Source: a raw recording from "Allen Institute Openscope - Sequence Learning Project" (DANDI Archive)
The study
Head-fixed mice on a running wheel passively watch three 2 s natural movie clips (A, B, C) while two-photon microscopy images four visual cortical areas at two depths each. Random-order sessions come before and after training on the fixed sequence A-B-C. The study asks whether cortical neurons come to predict a learned sequence.

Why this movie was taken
It is one of many recordings, an excerpt starting 19 min into a random-order session with no earlier training on record; not chosen for its content. Awake female mouse 688426, 141 days, Cux2-CreERT2;Camk2a-tTA;Ai93: upper-layer excitatory neurons express GCaMP6f, which brightens when a cell fires. Single plane in lateromedial visual cortex (LM), 267 µm deep. Left: fluorescence. Right: dF/F against each pixel's clip median, 0 to +60%; flickering speckle is noise. 142 frames over 59.32 s (about 0.42 s each, 4 raw frames averaged), 1.2 µm pixels, motion-corrected, smoothed. Onsets (s; g = grey): A -1.2, g 0.8, C 2.8, C 4.8, g 6.8, C 8.8, g 10.8, C 12.8, A 14.8, g 16.8, g 18.8, B 20.8, B 22.8, C 24.8, A 26.8, B 28.8, A 30.8, C 32.8, B 34.8, B 36.8, C 38.8, g 40.8, C 42.8, B 44.8, g 46.8, B 48.8, A 50.8, B 52.8, B 54.8, A 56.8, C 58.8. Running: mainly 3-18, 33-42 and 45-54 s.

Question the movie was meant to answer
Which LM cells are active, when, and does activity relate to clip, grey screen or running?

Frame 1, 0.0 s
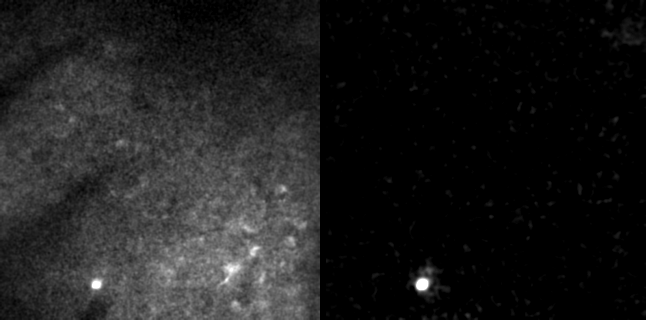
This is a patch of lateromedial visual cortex, a higher area that receives much of its input from V1. At 267 µm, the plane probably lies in deep layer 2/3 or near the layer 4 border. The labelled cells are Cux2-lineage excitatory neurons. When one spikes, calcium enters through voltage-gated channels and binds GCaMP6f, which brightens quickly and fades over several hundred milliseconds, so each 0.42 s frame summarises recent firing rather than single spikes. The diffuse glow between cells is neuropil, their interwoven dendrites and axons, and the dark bands are probably shadows of overlying blood vessels. The recording asks whether these neurons follow particular clips, grey screen or running, before any sequence has been trained.

Clip A has been playing for 1.2 s and the mouse is not in a main running bout. Activity is sparse: one compact soma is far above its own median, so it has probably just fired a burst, and the weak halo around it could be its dendrites or out-of-focus light. The bright cell bodies and branching processes farther along the tissue barely register in dF/F, so their brightness is resting fluorescence, not a current response. One frame cannot show whether clip A drives the active cell.

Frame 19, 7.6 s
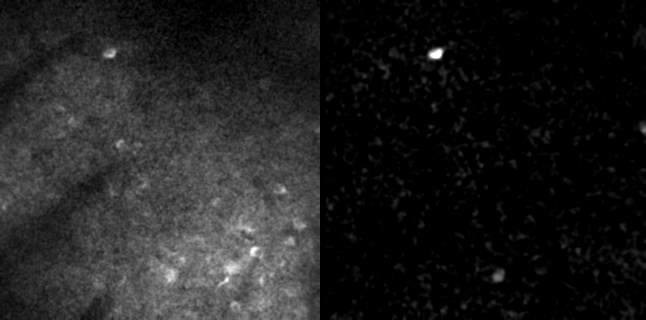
Activity passes from one small set of cells to another, with no sign of a population-wide response. The neuron that was active at the start loses its signal gradually through grey, the first C and into the second. Its fluorescence rise halves in about 2 s, is still near 24% dF/F at 5.0 s and reaches the noise by about 6 s. That is slower than GCaMP6f's usual decay, so the cell probably kept firing at a falling rate or had to clear a large calcium load. Its decay runs across the stimulus changes and the start of running, with no fresh rise at either.

Within 1 s of the first C, just after running began, thin curved processes, probably dendrites or axons, lit up briefly at the tissue edge. One soma among the brighter cells then rose modestly around the start of the second C. Now, 0.8 s into grey, a different soma beside the far vessel shadow has fired strongly, and another is weakly active. This could be a response to C ending, running-related drive or spontaneous firing, and a single occurrence cannot separate them.

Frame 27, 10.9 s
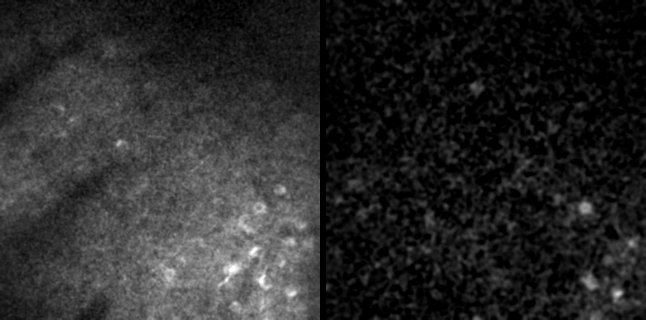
Firing shifts from scattered cells to the brighter cluster. The soma beside the vessel shadow stays strong through most of grey, then fades to near baseline by 10.5 s. A cell at the tissue edge fades slightly earlier. A third soma across the vessel shadow is bright by 8.8 s, too close to the C onset to credit the clip.

About 0.9 s into C, a clustered neuron fires strongly, and calcium also rises in a curved process, probably a dendrite invaded by back-propagating spikes. At 10.1 s, 1.3 s into C, five more somata in and around the cluster rise within one frame, the widest recruitment so far. Most have dropped by 10.5 s and only a neighbour of the first cell stays strong, as expected for brief bursts, perhaps from input shared at one moment of the clip or during running. The thin processes of the first C lie more than 300 µm away and stay dark in this C, so they neither belong to this neuron nor follow every C.

At 10.9 s, several somata, one ring-shaped with a dark nucleus, and the neuropil rise modestly. Shared input during running could explain this, but so could slight axial brain movement. Grey began too recently to be a clear cause.

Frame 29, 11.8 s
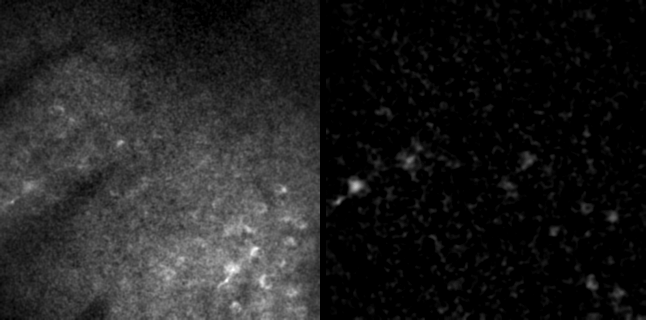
After C gives way to grey, a scattered set of neurons probably fires within the same half second. By 11.4 s, 0.6 s into grey, a soma beside the vessel shadow rises strongly together with an adjoining process, probably a dendrite carrying back-propagating spikes. Two small structures in the middle of the tissue light up with it. The ring-shaped soma, already raised at 10.9 s, peaks as well.

By 11.8 s the ring-shaped cell and the middle pair have dropped sharply, and the cluster is weaker. The soma beside the vessel shadow and its process stay bright, with a weaker patch nearby, so calcium is not following one shared time course. The neuropil rise has also gone, which argues against steady running drive to the whole network. The ring itself also fades from the plane while neighbouring somata change in sharpness, so axial movement during running may exaggerate some rises and falls.

Activity beside a vessel shadow also followed the earlier grey onset, but that grey period too came after C and during running, so an offset response, grey and locomotion remain confounded.

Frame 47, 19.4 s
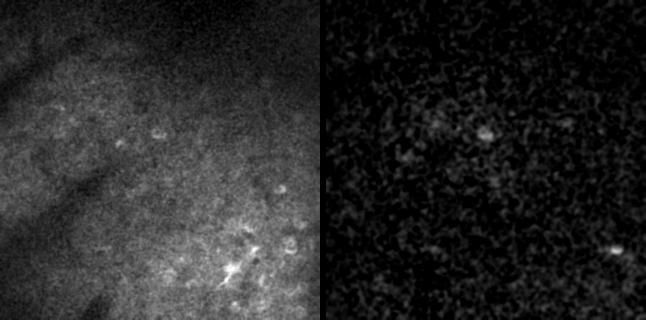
The neurons keep firing in brief, separate episodes, and different cells take over each time. By 13.0 s the soma beside the vessel shadow has lost about half its signal, while several upper-tissue somata are weakly active. The looping processes at the tissue edge are the same ones that lit up in the first C. They are faint at 12.6 s, around C onset, peak by 13.0-13.5 s and are nearly gone by 13.9 s. The steady tissue beside them looks the same in both episodes, so calcium in these neurites, rather than a focal shift, is the likelier cause. They stayed dark in the two Cs between, so any link to C is unreliable, and running is now slowing instead of starting. One soma toward the tissue edge fires strongly from 13.0 s and stays active to 14.3 s, well into C. At 15.6 s, 0.8 s into A, a cell beyond the vessel shadow, only faintly active before, fires very strongly, then is near baseline by 16.8 s, as expected for one burst.

The vessel-side soma is silent at 15.6 s, after C gave way to A, and in the later grey, which weakens a simple C-offset or grey response. Activity is nearly absent at 18.1 s, just as running ends, yet at 19.4 s a ring-shaped soma and a clustered cell fire, so running is not required. The faint widespread rise then could be neuropil activity or slight axial settling.

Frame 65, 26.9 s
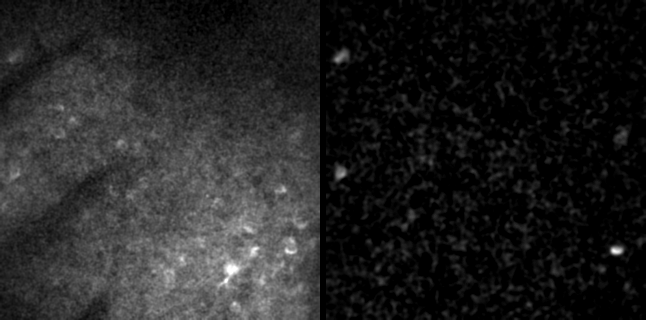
Small, changing groups of neurons keep firing outside the main running bouts, so locomotion is not needed for this activity. The ring-shaped soma is silent by 20.6 s, late in grey, when three neighbouring somata near the cluster rise modestly together and then fade by 21.9 s, perhaps through shared local input. A cell at the tissue corner is already active before B starts and stays bright to 23.1 s, so B onset did not trigger it. The soma that was bright at the start of the movie is weakly active again at 22.3 s, late in B.

The strongest joint event comes at the switch from the second B to C. At 24.8 s six widely separated somata rise within one frame while the mouse is still. They include the outer clustered neuron seen at 19.4 s and a soma beyond the upper vessel shadow. Three had begun to rise at 24.4 s, so the end of B as well as C onset may have driven them. The outer clustered neuron is already declining by 25.7 s and reaches about 15% dF/F at 26.5 s. It had also fired in grey and moderately in B, so it is not exclusive to C. The soma beyond the vessel shadow falls more slowly and stays weakly active into A. At 26.9 s, as A begins, the clustered neuron rises again and an edge cell is newly active, too early to credit A with confidence.

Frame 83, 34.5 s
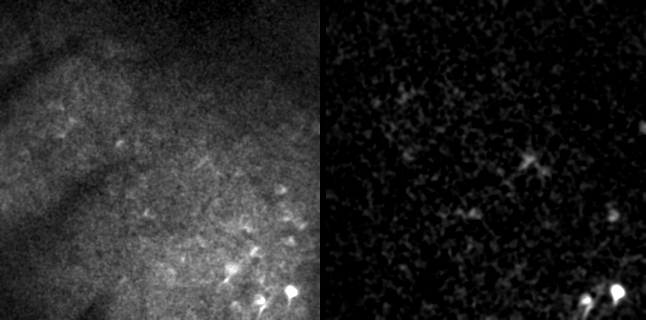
The network hands activity between two clustered neurons before small, changing groups take over. About 0.5 s into A, at 27.4 s, the stalked neuron nearer the branching cell fires very strongly, with calcium in two attached processes, probably dendrites carrying back-propagating spikes. It is the cell that fired 0.9 s into an earlier C, so it is not exclusive to C. The outer clustered neuron meanwhile falls almost to baseline by 27.8 s, then jumps to a strong signal at 28.2 s, late in A, holds it 0.6 s into B and is near baseline by 30.7 s. This is a second episode of spiking, not slow clearance of the first. It is silent at 0.4 and 1.7 s into the next C, which weakens any C preference.

Other cells fire more briefly: two different mid-tissue somata are active early and late in B, a lower-edge soma peaks 0.3 s into A at 31.1 s, and another ring-shaped soma follows at the end of that A. At 33.2 s, just after C and running start, activity is almost absent. By 34.5 s two neighbouring lower-edge neurons are strongly active, with calcium in attached processes, probably dendrites. The smaller signal belongs to the soma that rose late in B and peaked in A, so that cell is not exclusive to C or running. Weak branching signals elsewhere may be neurites or slight axial movement.

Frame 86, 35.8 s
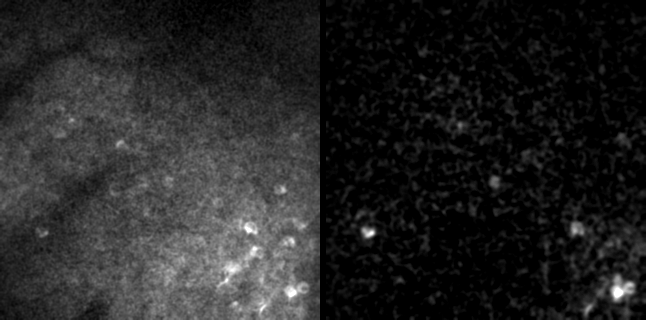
Several neurons scattered across LM become active together about 1 s into B, after a near-quiet start to the clip. The lower-edge pair and the branching mid-tissue signal drop sharply by 34.9 s, just as B begins, and only the larger edge soma stays moderately active through 35.3 s. At 35.8 s that soma rises again. A ring-shaped neighbour touching it, a ring-shaped soma in the cluster, a soma beyond the vessel shadow and a weaker mid-tissue cell appear within one frame, and the neuropil around the edge cells lifts slightly.

A shared moment in B could drive this, since LM receives visual input through V1, and the immediate repeat of B offers a test at about 37.8 s. The mouse is running, however. Bright stalks at 34.5 s give way to crisp rings at 35.8 s, so axial movement may exaggerate both the earlier drop and this rise, including the strong edge-pair signal I attributed to firing.

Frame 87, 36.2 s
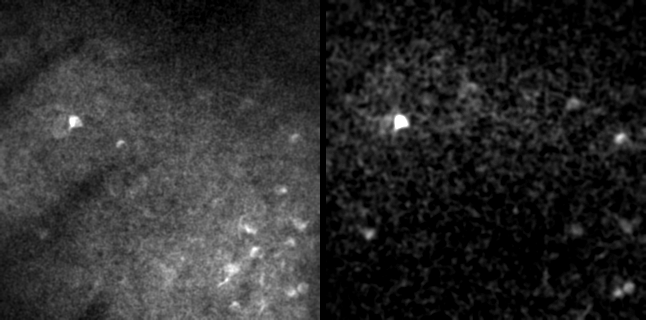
Activity moves to a different set of neurons about 1.4 s into B, so the group seen at 35.8 s does not stay active together. A soma between the two upper vessel shadows goes from near baseline to the strongest signal in the tissue within one frame, which fits a burst of spikes. The larger rounded body touching it rises only faintly, perhaps from weak activity or spillover light. A soma at the far edge also strengthens, and the neuropil across the upper tissue lifts, most clearly around the burst cell.

Meanwhile the larger lower-edge soma, the cell beyond the lower vessel shadow and the clustered soma all weaken, and the mid-tissue cell is lost. Different cells may prefer successive moments of B; the repeat would test the burst cell near 38.2 s. The steady cells and background show no jump in position or sharpness here, only a slow change over seconds of running, so altered firing explains this exchange better than axial movement.

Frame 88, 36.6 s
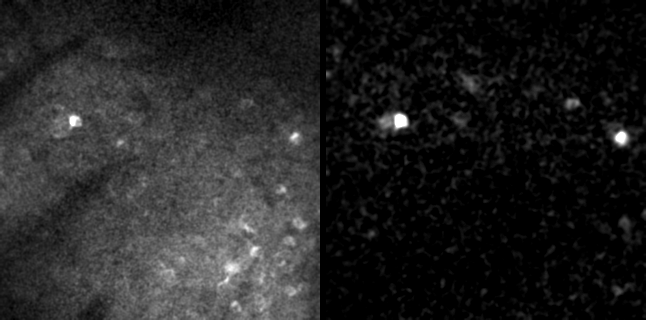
Calcium is now concentrated in two neurons late in B, 0.2 s before the clip repeats. The soma between the upper vessel shadows stays as strong as the display can show, so it probably kept spiking or still holds calcium from its burst. The far-edge soma, moderate at 36.2 s, climbs to a similar level, which indicates further spiking. The rounded cell touching the burst neuron stays weakly raised and a small ring-shaped soma farther along stays weakly active, while the lower-edge pair and the cell beyond the lower vessel shadow fall close to baseline.

The steady cells keep their position and sharpness between these frames, which makes firing the better explanation for both strong signals. The two cells start and grow at different times, as expected if each prefers a different moment of B, but running or spontaneous firing could do the same. In the repeat, the edge cell should peak near 38.6 s if B drives it.

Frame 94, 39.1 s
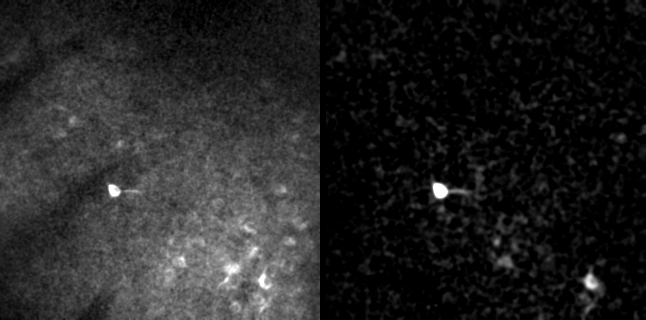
The immediate repeat of B fails to bring back the first presentation's activity, so those responses now look less reliably tied to the clip. The burst soma between the upper vessel shadows and the far-edge soma dim through the repeat, with no fresh rise near 38.2 or 38.6 s. The scattered group from 35.8 s does not reassemble at 37.9 s either. Adaptation to an immediate repeat could suppress a real response. The roughly 2 s fade suggests a large calcium load or firing at a falling rate. A soma beyond the uppermost vessel shadow joins at 37.0 s, peaks at 37.4 s and fades too.

LM is almost quiet by 38.7 s. About 0.3 s into C, a soma beside the lower vessel shadow fires strongly, with calcium in a thin process, probably a dendrite, while the stalked clustered neuron rises with a process of its own. That neuron also fired 0.9 s into an earlier C, but it was silent in the previous C and very active in A at 27.4 s, so C is not its reliable driver. C onset could drive both cells now, but near-silence at the same point in the previous C argues against a reliable response. Running continues throughout, so it alone does not set which cells fire.

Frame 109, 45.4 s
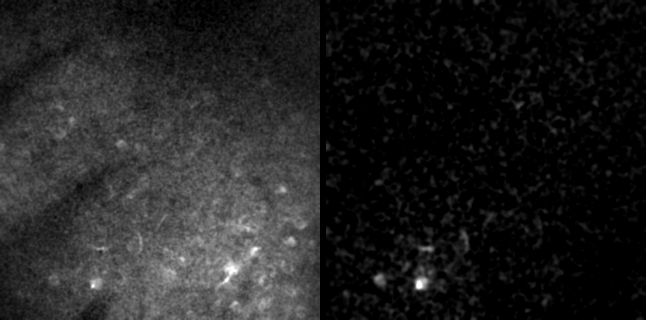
LM falls nearly silent, then a few different neurons fire. The vessel-side soma and the stalked clustered neuron lose most of their calcium before C ends, as expected for brief bursts. Only weak patches remain in grey at 41.2 s, although the running bout is only now slowing, so locomotion without a clip does not recruit much activity here. At 43.3 s, 0.5 s into the next C, the vessel-side soma is still silent, which further weakens C onset as its reliable driver.

Late in that C, a soma at the tissue margin beyond the vessel shadows is strongly active and two mid-tissue cells are weakly active; all have faded by 45.4 s. Now, 0.6 s into B and just after running resumes, two somata near the lower vessel shadow are active, along with thin processes, probably dendrites or axons. The brighter soma, already rising 0.2 s into B, lies where the first neuron of the movie fired during A, so it is probably that cell and not tied to one clip. The thin processes could carry locomotion-linked input or belong to nearby cells. Those seen near 3 s are different neurites that returned at 13 s while running slowed, so they give no support for a running signal.

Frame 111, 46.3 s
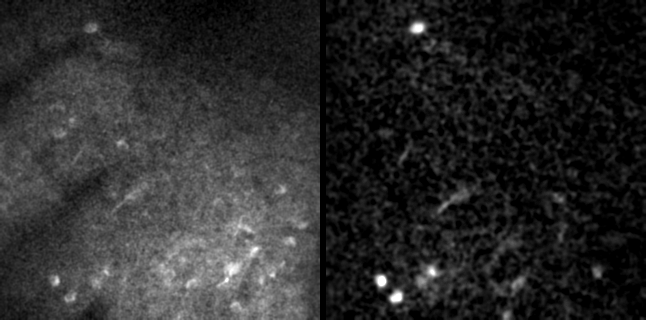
LM now recruits more neurons about 1 to 1.5 s into B, with running barely under way. Beside the lower vessel shadow, the weaker of the two active somata climbs to a strong signal by 45.9 s and holds it, while its partner fades, so the two do not share one time course. By 46.3 s a soma next to the persistent cell, another nearby, and one beyond the uppermost vessel shadow appear within one frame, which fits near-synchronous bursts. The diffuse neuropil signal rises with them, as shared input to the patch would produce.

A ring-shaped soma between the upper vessel shadows rises only moderately at 45.9 s and is lost by 46.3 s. Nothing in that region repeats the strong burst seen 1.4 s into an earlier B, further weakening that cell's link to the clip.

The thin processes from 45.4 s vanish and different ones appear farther into the tissue. The steady tissue shows no jump between these frames, so calcium in separate neurites is likelier than a focal shift, although a brief movement cannot be excluded.

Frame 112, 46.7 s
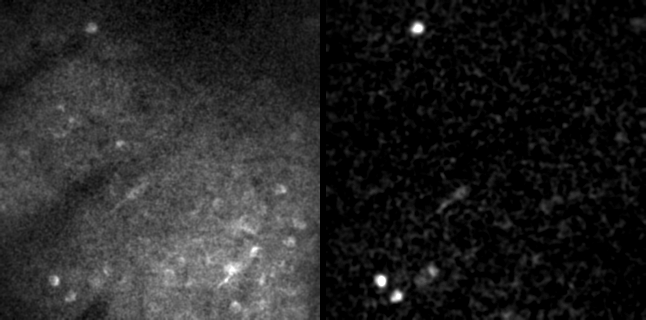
LM narrows to a few active neurons as B ends, with no new strong cell joining. Three somata keep high calcium: the persistent cell beside the lower vessel shadow, its immediate neighbour, and the soma beyond the uppermost vessel shadow. The neighbour dims only slightly. Continued spiking or calcium left over from a burst would both look like this over one frame. The other nearby soma drops by roughly half, as GCaMP6f decay after a brief burst would allow.

The weak mid-tissue and cluster signals are mostly lost, along with one thin process and the faint neuropil lift. The longer process beside its wider body persists but dims, and is probably a dendrite joining a soma near the plane. Axial movement could contribute to the weaker losses, but the steady tissue shows no jump, and the strong somata stay bright. Firing therefore remains the better explanation for their abrupt onsets at 46.3 s. Grey is due at 46.8 s, within about the length of this 0.42 s frame, so the end of B can explain little of the narrowing but cannot be fully excluded.

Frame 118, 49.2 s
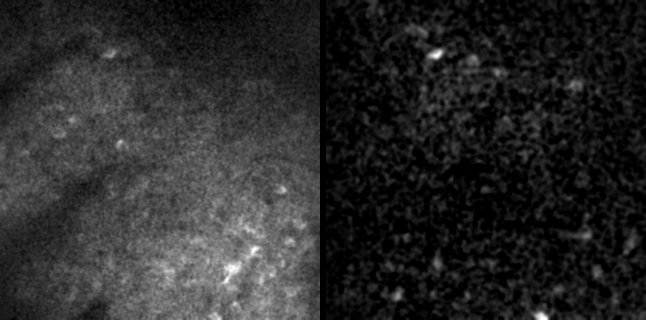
LM quiets during grey, then a different group of cells appears as B begins. The persistent cell beside the lower vessel shadow loses its calcium in about 1.3 s, as expected once spiking stops. Its neighbour keeps a weak residue, and the soma beyond the uppermost vessel shadow falls more slowly. That soma brightens slightly at 48.4 s as the mid-tissue process faintly returns, which could be a small focal shift or weak renewed firing. Few cells are recruited although running continues, as in the earlier grey near 41 s, so locomotion without a clip again appears weakly effective here.

At 49.2 s, 0.4 s into B, a soma near the slowly fading one and another at the lower tissue edge become strong within one frame. The first is the cell beside the upper vessel shadow that fired in grey at 7.6 s, so it does not need B. Weaker patches and a neuropil rise spread through the upper tissue. B onset could drive them, but no such group appeared early in previous Bs. The steady tissue shows no jump, so firing is the likelier cause of the strong onsets, although brief movement may add to the weaker patches.

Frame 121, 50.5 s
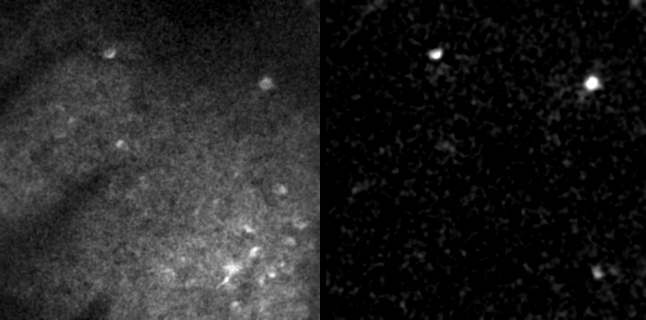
LM concentrates its strong activity in two widely separated neurons as B runs toward its end. The soma near the upper vessel shadow that appeared at 49.2 s strengthens by 49.6 s, stays high to 50.1 s and dims only slightly by 50.5 s. Its persistence for over a second while the weaker upper-tissue patches fade indicates repeated firing. The lower-edge soma falls from about 53% to 30% dF/F by 49.6 s and 12% by 50.1 s, a stepwise decay that fits a brief burst better than movement out of the plane.

About 1.3 s into B, a round soma on the far side of the upper tissue emerges from near baseline and climbs further by 50.5 s, as expected if it keeps spiking. A mid-tissue soma rises only weakly and briefly, and one beside the cluster becomes moderately active. These staggered time courses could reflect different moments of B, but running continues and spontaneous firing remains possible. A has not yet begun, so it drives none of this.

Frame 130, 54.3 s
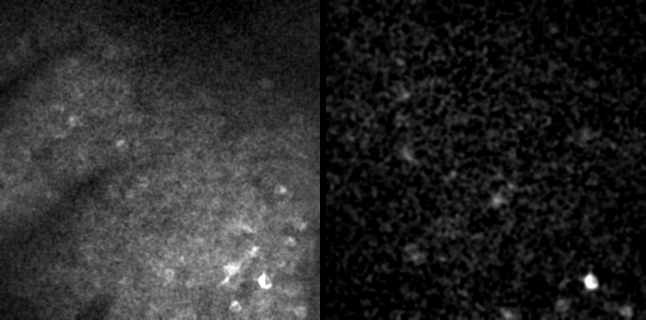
LM's strongest activity passes to the lower edge during A, then to neurons near the cluster in B. By 51.3 s, 0.5 s into A, a lower-edge soma goes from near baseline to strongly active. It stays high until 53.4 s, 0.6 s into B, and is weak by 53.9 s. That plateau fits repeated firing through A, and the A due at 56.8 s can test the link. The cell was silent in every earlier A, so this is no reliable A response.

The far-side soma fades through A. The soma near the upper vessel shadow weakens to about 25% dF/F, then doubles at 52.2 s. The steady tissue does not jump then, so renewed firing is likelier than axial movement.

By 53.4 s, about 0.6 s into B, the stalked clustered neuron is strongly active and it climbs further at 53.9 s, when another soma across the branching cell joins it. Calcium also fills the tapering stalk, probably a dendrite. This same neuron fired in Cs at 9.7 and 39.1 s and in A at 27.4 s, so B is not its only driver. By 54.3 s it remains bright but its stalk signal and the second soma have faded, so movement may contribute as running ends. The immediate repeat of B offers a test near 55.5-55.9 s, though earlier Bs recruited different cells at this phase.

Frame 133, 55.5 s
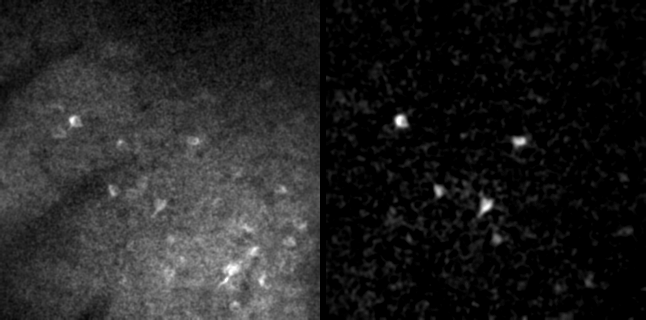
LM hands its activity from the clustered neuron to several cells farther up the tissue as B repeats, and running has essentially ended, so locomotion is not needed for this recruitment. The clustered neuron stays strong to 54.7 s, then loses most of its calcium by 55.5 s, as expected once spiking stops. The soma between the upper vessel shadows that burst at 36.2 s starts to rise again at 54.3 s, is clear at 54.7 s and climbs through 55.5 s. Both rises begin about 1.4 to 1.9 s into the first B of an immediate pair, so late content of B could drive this cell, now without running. It stayed silent at that phase in five other Bs and did not fire afresh in the earlier repeat, so the response would have to be unreliable, or the match is chance.

By 55.1 s a triangular mid-tissue neuron and a small soma below it are active. The triangular cell strengthens, with calcium in its tapering process, probably a dendrite, while the small soma fades. Two more somata appear within one frame or climb sharply at 55.5 s; the one beside the lower vessel shadow is probably the cell that fired in C at 39.1 s. These staggered rises suggest separate bursts, though the brain settling axially could add to the abrupt onsets.

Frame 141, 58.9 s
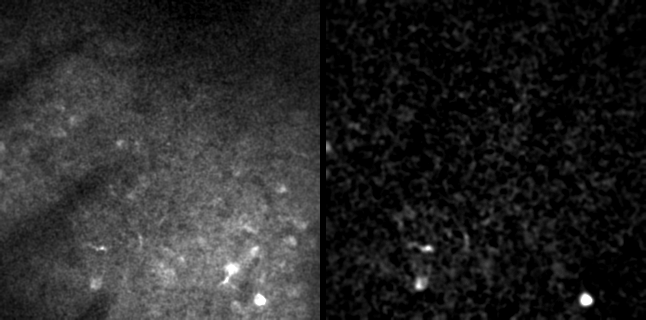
LM passes its activity to new neurons again as B ends and A plays, finishing with one strong lower-edge cell. The mid-tissue group fades by 56.8 s, except for a far-side soma that stays strong from 56.0 to 56.8 s and is weaker by 57.6 s, consistent with a burst and calcium clearance. The stalked clustered neuron stays silent at 56.0 s, so the B repeat does not recover its response. Two somata beyond it instead become active and fade during A; the stronger is the outer clustered neuron that fired around 25 and 28-30 s, now in another stimulus context.

A lower-edge soma is weak 0.4 s into A, then strong by 58.5 s and still strong now, so it probably kept firing. It lies about 30 µm from the lower-edge neuron of the previous A, which stays silent, so that A response failed its test. The cell active now also peaked in A at 31.1 s and in C at 34.5 s, at different moments, which gives little support for A tuning.

The soma newly visible near the lower vessel shadow lies where the movie's first neuron fired, and fired again in B at 45.0 s. It appears with the same thin processes as then, but C has only just begun, too recently to explain them with confidence. Across this minute new bursts have been somewhat rarer in grey than in clips and have not tracked running, but no single cell follows one clip reliably.

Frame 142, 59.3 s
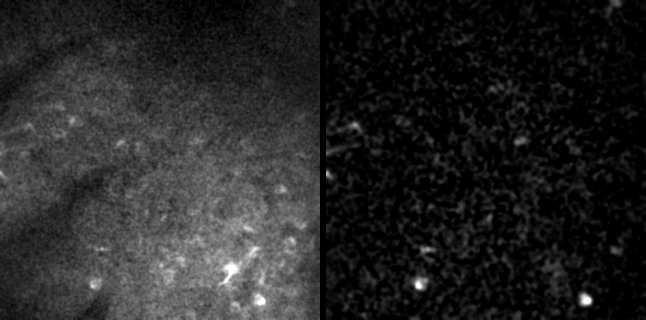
LM shows a recurrent, weak signal 0.5 s into C, while two neurons keep the high calcium they already had. The lower-edge soma dims only slightly, and the soma near the lower vessel shadow holds its level, so both may still be spiking or clearing calcium from earlier firing. Persistence over two frames supports firing rather than a brief focal shift for the second cell.

The fine, nearly parallel neurites and the small bright body that emerge at the tissue edge between the vessel shadows are the ones that lit up within 1 s of C onset near 3 and 13 s. They have now appeared in three of nine Cs and at no other time. The steady tissue beside them does not share a change across the three episodes, so calcium in these dendrites or axons is likelier than axial movement. The mouse was starting to run, slowing, and at rest on the three occasions, so running does not explain them. They are the closest thing here to a C-linked signal, but six Cs without them and the choice of one structure among many make chance hard to exclude.

The short process near the lower soma loses about half its signal and the curved one disappears, as thin dendrites can clear calcium quickly. A faint mid-tissue patch also appears, but nothing resembles a strong population response to C onset.

